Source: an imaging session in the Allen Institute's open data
# A handful of cells answer each familiar picture, and the eye helps choose which ones

One neuron in this mouse's visual cortex answered a familiar photograph on 99% of flashes when the eye rested to one side. With the eye about eight degrees the other way, it answered 8%. A second neuron did the reverse for the same photograph, rising from no answers to 66%. Nothing on the screen had changed.

Such shifts matter because very few cells answered reliably. Of 476 excitatory neurons, only 13 clearly answered any picture on more than a quarter of its flashes. An hour of well-learned pictures drew no more total activity from this patch of cortex than a blank screen did. Yet a quarter-second flash left enough of a trace to name the picture nearly nine times in ten.

## The circuit and the experiment

The cells lay 175 micrometres deep in the primary visual cortex, in layer 2/3. Excitatory neurons there combine input from layer 4 with input from each other and from distant areas, and send the result to higher visual areas. Each is driven by a small region of the visual field, its receptive field, and held in check by strong local inhibition.

The mouse, a 111-day-old female in the Allen Institute's Visual Behavior project, had learned to lick for water when a flashing picture changed. She had seen the same eight pictures, here called A to H, in 20 earlier sessions. This was her first passive session with them, with the spout withdrawn and nothing to earn. Pictures appeared for 250 ms every 750 ms for an hour, with 354 changes of picture and 165 omitted flashes. Five minutes of blank grey came before and after, followed by ten showings of a 30-second film. She ran during only 7% of flashes, nearly all after minute 38.

The cells carried the slow calcium indicator GCaMP6s. It reports bursts of spikes better than single ones, so a quiet cell here is not necessarily silent. "Activity" means the summed size of calcium events, and a cell "answers" a flash if it has an event within about 0.4 s. Responses began 65 to 100 ms after picture onset. All measurements come from this one session, and other work is named as such.

## Thirteen cells give nearly half the response

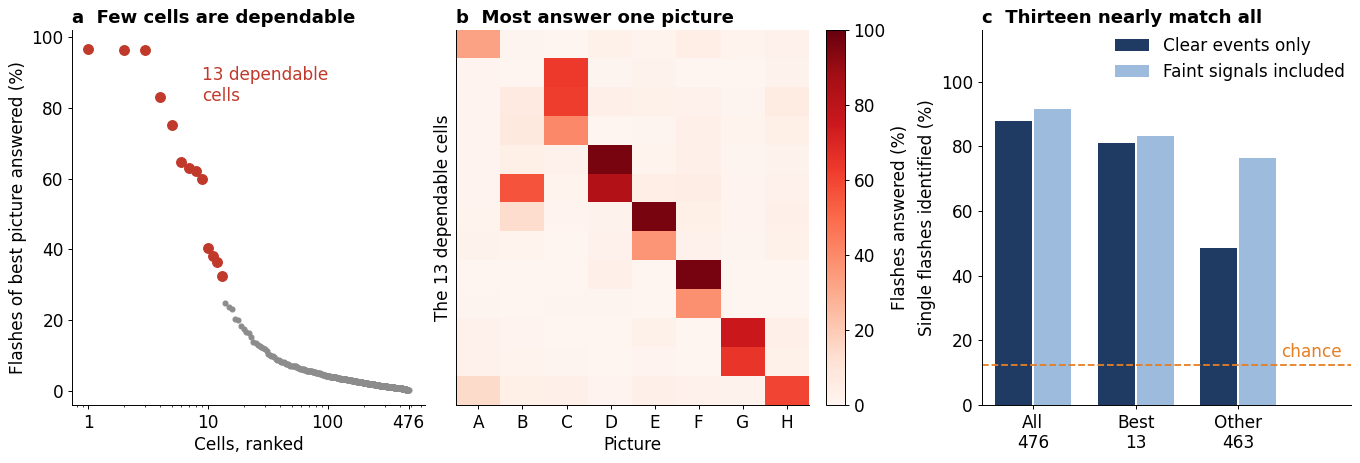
Many cells knew something about the pictures. Two thirds (314) timed their activity to the flash cycle, and 216 favoured particular pictures more than chance allows. But the typical selective cell answered only 3.5% of the flashes of its favourite. An average flash was followed by events in 5.5 cells, about the same as the 5.8 active in an equal stretch of the closing blank screen. A picture changed which cells were active much more than how many.

The 13 dependable cells topped a steep ranking (panel a). Nine answered more than half the flashes of their picture. Three answered about 97%, over more than 550 flashes each. For 11 of the 13, the second-best picture drew less than a tenth of the best response (panel b). Together these 2.7% of cells produced 45% of the activity that followed flashes.

A simple readout, tested on stretches of the hour it had not seen, identified 88% of single flashes from all cells, against 12.5% by chance (panel c). The best 13 alone gave 81%, and the other 463 together gave 49%. Picture B had no dependable cell of its own and was the hardest to recognise, at 69%.

The 13 were nearly sufficient, but they had no monopoly. Counting calcium rises too faint to register as events, about 20 cells were dependable, and the other 463 identified 76% of flashes. Some of that faint signal may be light from surrounding fibres.

Yoshida and Ohki (2020) likewise found that about 1.5% of cells in awake mice responded to a given natural image, and that a few strong responders sufficed to reconstruct it. The probable mechanism is a high firing threshold set by inhibition, which only cells closely matched to their part of the picture can cross. Long training may have thinned the response further, but no unfamiliar still pictures were shown for comparison.

## Eye position helps decide which cells answer

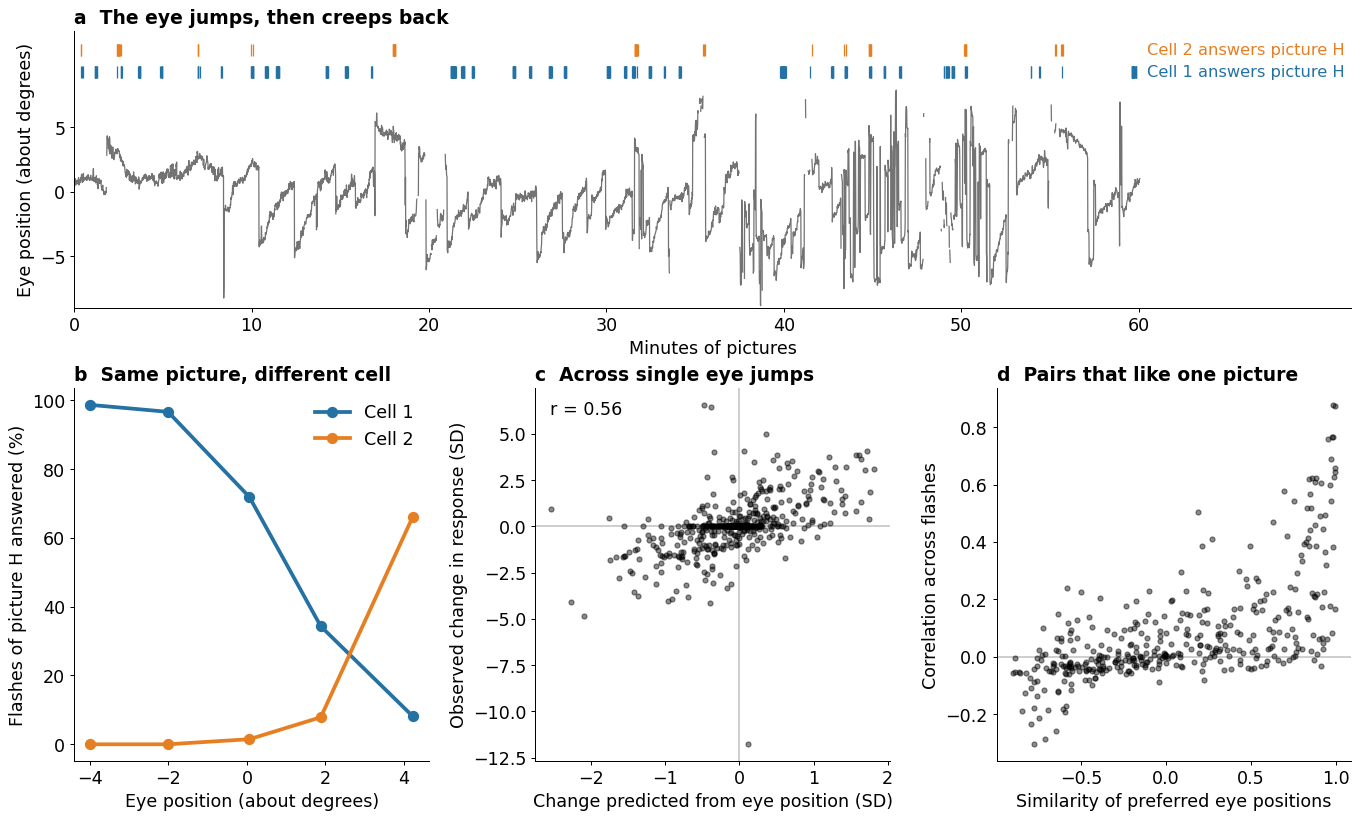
The eye jumped sideways 151 times during the pictures, typically by five or six degrees. In quiet periods it then crept back over a minute or two (panel a). Ninety per cent of flashes arrived within a horizontal range of about ten degrees and a vertical range of about two. These angles assume a standard eye size and camera scale.

That small range was enough to switch cells on and off (panel b shows the two striking cases from the opening). Horizontal eye position influenced 12 of the 13 dependable cells, and 21 of the 33 that answered more than a tenth of their picture's flashes. In the median dependable cell it predicted 21% of the flash-to-flash variation in response, and in the best case 48%. Pupil size predicted 9%, time in the session 7% and running 2%.

Single eye movements provide a natural experiment. On 110 occasions the eye jumped while the same picture went on flashing. Responses rose or fell within the next few flashes as each cell's preference at other times predicted (correlation 0.56; panel c). Slow drift in the recording could not do that.

A general change in arousal would not readily push two cells in opposite directions for one picture. The effect was just as strong with the mouse still. In 20 of the 21 cells it survived allowance for pupil, running, eyelid opening, time and brain movement together. The brain shifted by a micrometre or two with eye position, but resting brightness typically differed by only 1%, so the cells were probably not slipping out of focus.

The likely mechanism is geometry. A receptive field moves with the eye, and a few degrees can carry an edge into or out of the part that excites the cell. A signal about eye position itself cannot be excluded, since the pictures never moved.

The dependence had limits. The three most reliable cells kept answering on both sides, and eye position explained little in most weak responders. Still, a readout trained with the eye on one side fell from 87% correct to 69% when the eye was on the other. Part of what looks like unreliability in this circuit is probably a faithful response to a shifted retinal image.

## Cells that share a view fluctuate together

Preferring the same picture was not enough to make two cells partners. Among the 75 selective cells that answered more than 5% of their picture's flashes, 395 pairs shared a favourite. The 109 pairs that also favoured similar eye positions rose and fell together from flash to flash, with a mean correlation of 0.25 and a few above 0.8. The 200 pairs with opposing preferences averaged −0.01 (panel d above). The tight teams belonged mainly to pictures C and H, where like-minded pairs averaged about 0.4, against 0.1 for the other six.

Team members were scattered. They lay a median of about 170 micrometres apart, no closer than opposing pairs. On the blank screen their correlation fell to 0.02, so they were not pieces of one neuron, and they did not noticeably act together without their picture.

Measured eye position explained only part of the teamwork. Removing its effect lowered their correlation from 0.25 to 0.21. Between consecutive flashes with the eye steady, their responses still changed in step (0.16, against 0.04 for opposing pairs).

Excitatory cells with similar responses are known to connect preferentially (Ding and colleagues, 2025). A reasonable guess is that each team sees the same feature of the picture and shares inputs or excites its own members. Eye movements that the camera missed or misjudged could also contribute.

## At rest, each flash leaves a lull and a rebound

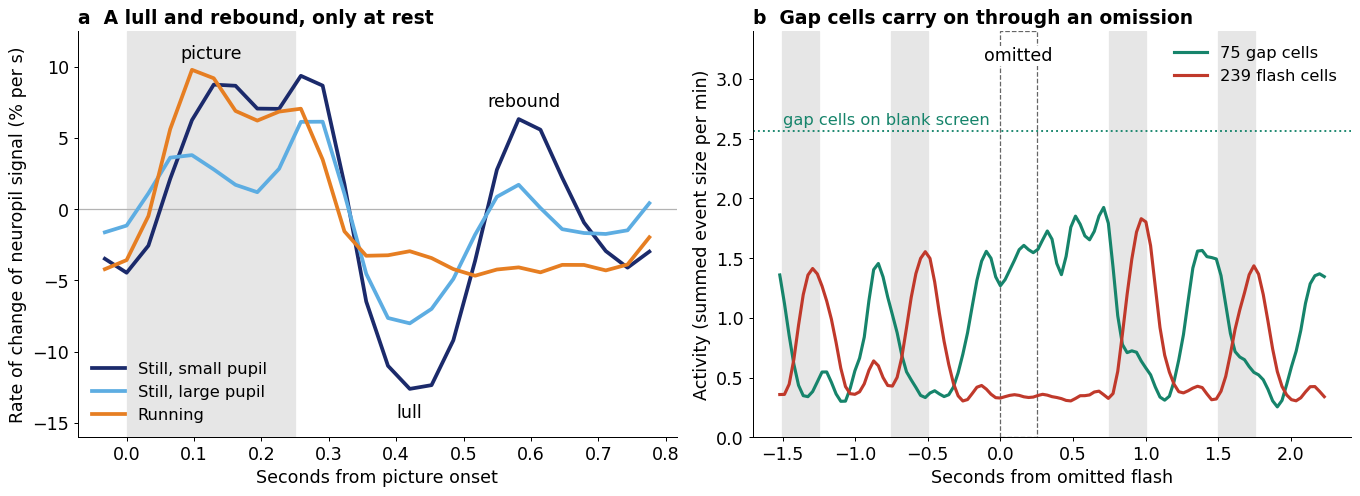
When the mouse sat still with a small pupil, the response outlasted the picture in a distinctive way. Across the field, cells produced 32 events per second as the picture ended. That fell to 6 per second just before the half-second mark, then rebounded to 19 at about 0.63 s, with the screen still grey.

The neuropil, the mesh of axons and dendrites between the cell bodies, showed the same sequence after all eight pictures (panel a). Its brightness went from falling steeply to rising again, a swing of 17% per second with a small pupil and 8% with a large one. After an omitted flash the swing was less than a third of its usual size, so the picture was its main trigger.

Running abolished the swing, although the initial rise in the neuropil was about as large as with a small pupil. Cell responses to repeated pictures were 1.7 times larger during running than at rest. The rebound returned once the running bouts ended, so it had not simply worn out. The pupil widened through the hour, but even within five-minute stretches a smaller pupil went with a larger swing.

The rebound came about 0.3 s after the preceding peak, like one cycle of a 3 Hz rhythm. Familiar stimuli are known to evoke oscillations near 5 Hz in this area (Gao, Lim and Chubykin, 2021). This may be a slower relative, produced by inhibition and release in the loop between thalamus and cortex. That is a guess, and the match is imperfect: movement weakens that rhythm without abolishing it. A delayed response to the picture's disappearance is also possible.

## Some cells are most active when the picture is gone

Of the 314 cells tied to the flash cycle, 75 peaked late in the grey gap, around the time the next picture was due. These gap cells were about three times more active then than during the response to the picture. Their timing could be mistaken for anticipation.

Omissions suggest a simpler account (panel b above). When a flash failed to come, the gap cells carried on, with at most a slight upward creep, until the next picture shut them down. Across the whole field, at most one cell clearly raised its activity at any stage of an omission.

A vigorous minority dominated the group, with nine cells producing half of its activity in the gaps. On the closing blank screen, with no rhythm to anticipate, the group's average rose higher still (dotted line), but four cells supplied two thirds of it. The typical gap cell was only half as active there as in the gaps, so many may need the rebound from a picture.

Total activity during the picture hour was 70% of that on the closing blank screen and 47% of that on the opening one, when activity was still settling from a high start. Those four cells more than accounted for the first difference. Only 40% of all cells were individually more active on the closing blank screen than during the pictures, so the pictures did not quieten the whole population.

Each flash probably recruits broad inhibition, from which spontaneously active cells escape a few hundred milliseconds later. In this task, VIP interneurons, which inhibit other inhibitory cells, are suppressed by familiar pictures and ramp up during omissions (Garrett and colleagues, 2020). They could help release the gap cells, though no interneurons were recorded here.

## Repetition thins the crowd and largely spares the core

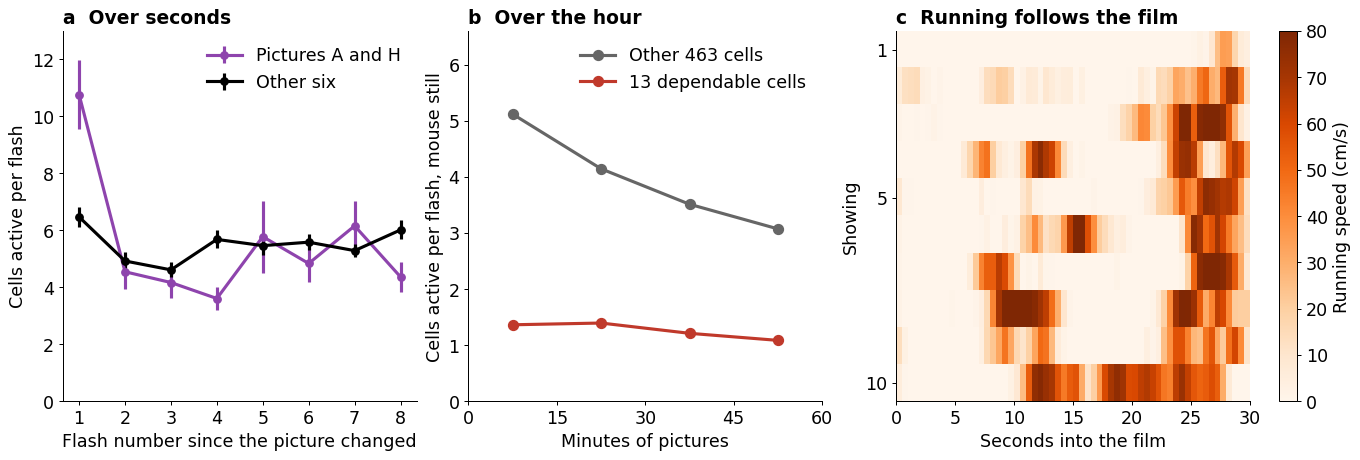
The first flash of a changed picture activated 7.5 cells. The second and third activated 4.8 and 4.5, and the count then recovered to a steady 5.4. Most of the extra recruitment came from two pictures (panel a). A and H activated 10.8 cells on arrival and 4.9 once repeated, while the other six managed 6.5 and 5.6. The same two stood out in both halves of the hour.

The dependable cells did not drop out. They answered 65% of first flashes and 63 to 69% of the next nine. Their first response was 1.2 to 1.6 times larger, depending on how the indicator's slow decay is allowed for. The neuropil, which pools many cells and their inputs, responded 2.4 times more strongly to a change than to a late repeat.

An unchanged picture returning after an omission recruited 1.34 times the usual number of cells, close to the 1.39 for a real change. A rest of just over a second therefore did nearly as much as a new picture. This fits recovery from short-lived adaptation, perhaps at depressed synapses, although an omission is also a surprise.

A slower thinning ran through the hour (panel b). With the mouse still, the number of other cells active per flash fell from 5.1 in the first quarter to 3.1 in the last. The number of dependable cells fell only from 1.4 to 1.1. Tissue brightness dropped just 2%, and the decline held at matched eye positions. Picture identification barely suffered, going from 87% to 85%.

Individual cells went their own ways: of the three most reliable, one doubled its response and another lost a third. The thinning need not be habituation to the pictures. The mouse grew more aroused as the hour passed, and the number of active cells also fell by about 40% between the opening and closing blank screens.

## The film recruits different cells and sets the mouse running

The film showed that this was not simply an unresponsive patch of cortex. It drove 2.5 times the activity of the pictures, or 2.2 times with the mouse still. Arousal probably helped, since the ratio fell to 1.7 when the pupil was wide in both. In all, 171 cells (36%) followed the film consistently across showings. Picture selectivity did not predict which: 34% of selective cells followed it, against 38% of the rest. Fewer than half of the 13 dependable cells did, and their joint activity fell about elevenfold. Their prominence probably reflected a good match to eight particular pictures more than any general excitability.

Unexpectedly, the mouse ran in the last six seconds of the film on all ten showings (panel c). She averaged 44 cm/s there and 11 cm/s elsewhere. Something in that passage presumably roused her, so some cells that seem to follow the film may be following her movement. Even so, about 70 cells followed it during still moments in the first 22 seconds.

## Cells that answer nothing still join in

Seventy-nine cells (17%) showed no detectable relation to pictures, flash timing or film, though they fired so rarely that a weak one could be missed. They were alive, as 77 produced at least five clear calcium transients. The typical one was nearly three times more active on the opening blank screen than during the pictures, but no more active on the closing one.

They also joined rare collective bursts. In a typical second of the picture hour, nine cells were active. On roughly 20 occasions, depending on how faint an event is counted, at least a tenth of the population fired within a second, reaching about 100 cells. Independent cells with the same rates never exceeded 28. Most bursts came with an abrupt eye movement or blink, which happened near only 14% of seconds overall, and the pupil widened by a median of 9% around them. About half fell during pictures A and H, twice their share. During bursts, an unresponsive cell's chance of being active rose from 0.9% to 9% per second.

These bursts probably mark moments of arousal, when movement-related input and a sudden shift of the retinal image lift many cells over threshold at once. The brain usually moved too, but the events had the slow decay of real calcium signals. The unresponsive cells may simply be tuned to things never shown. The second cell of the opening shows how easily that can happen: had the eye stayed a few degrees to one side, it would never have answered its picture.

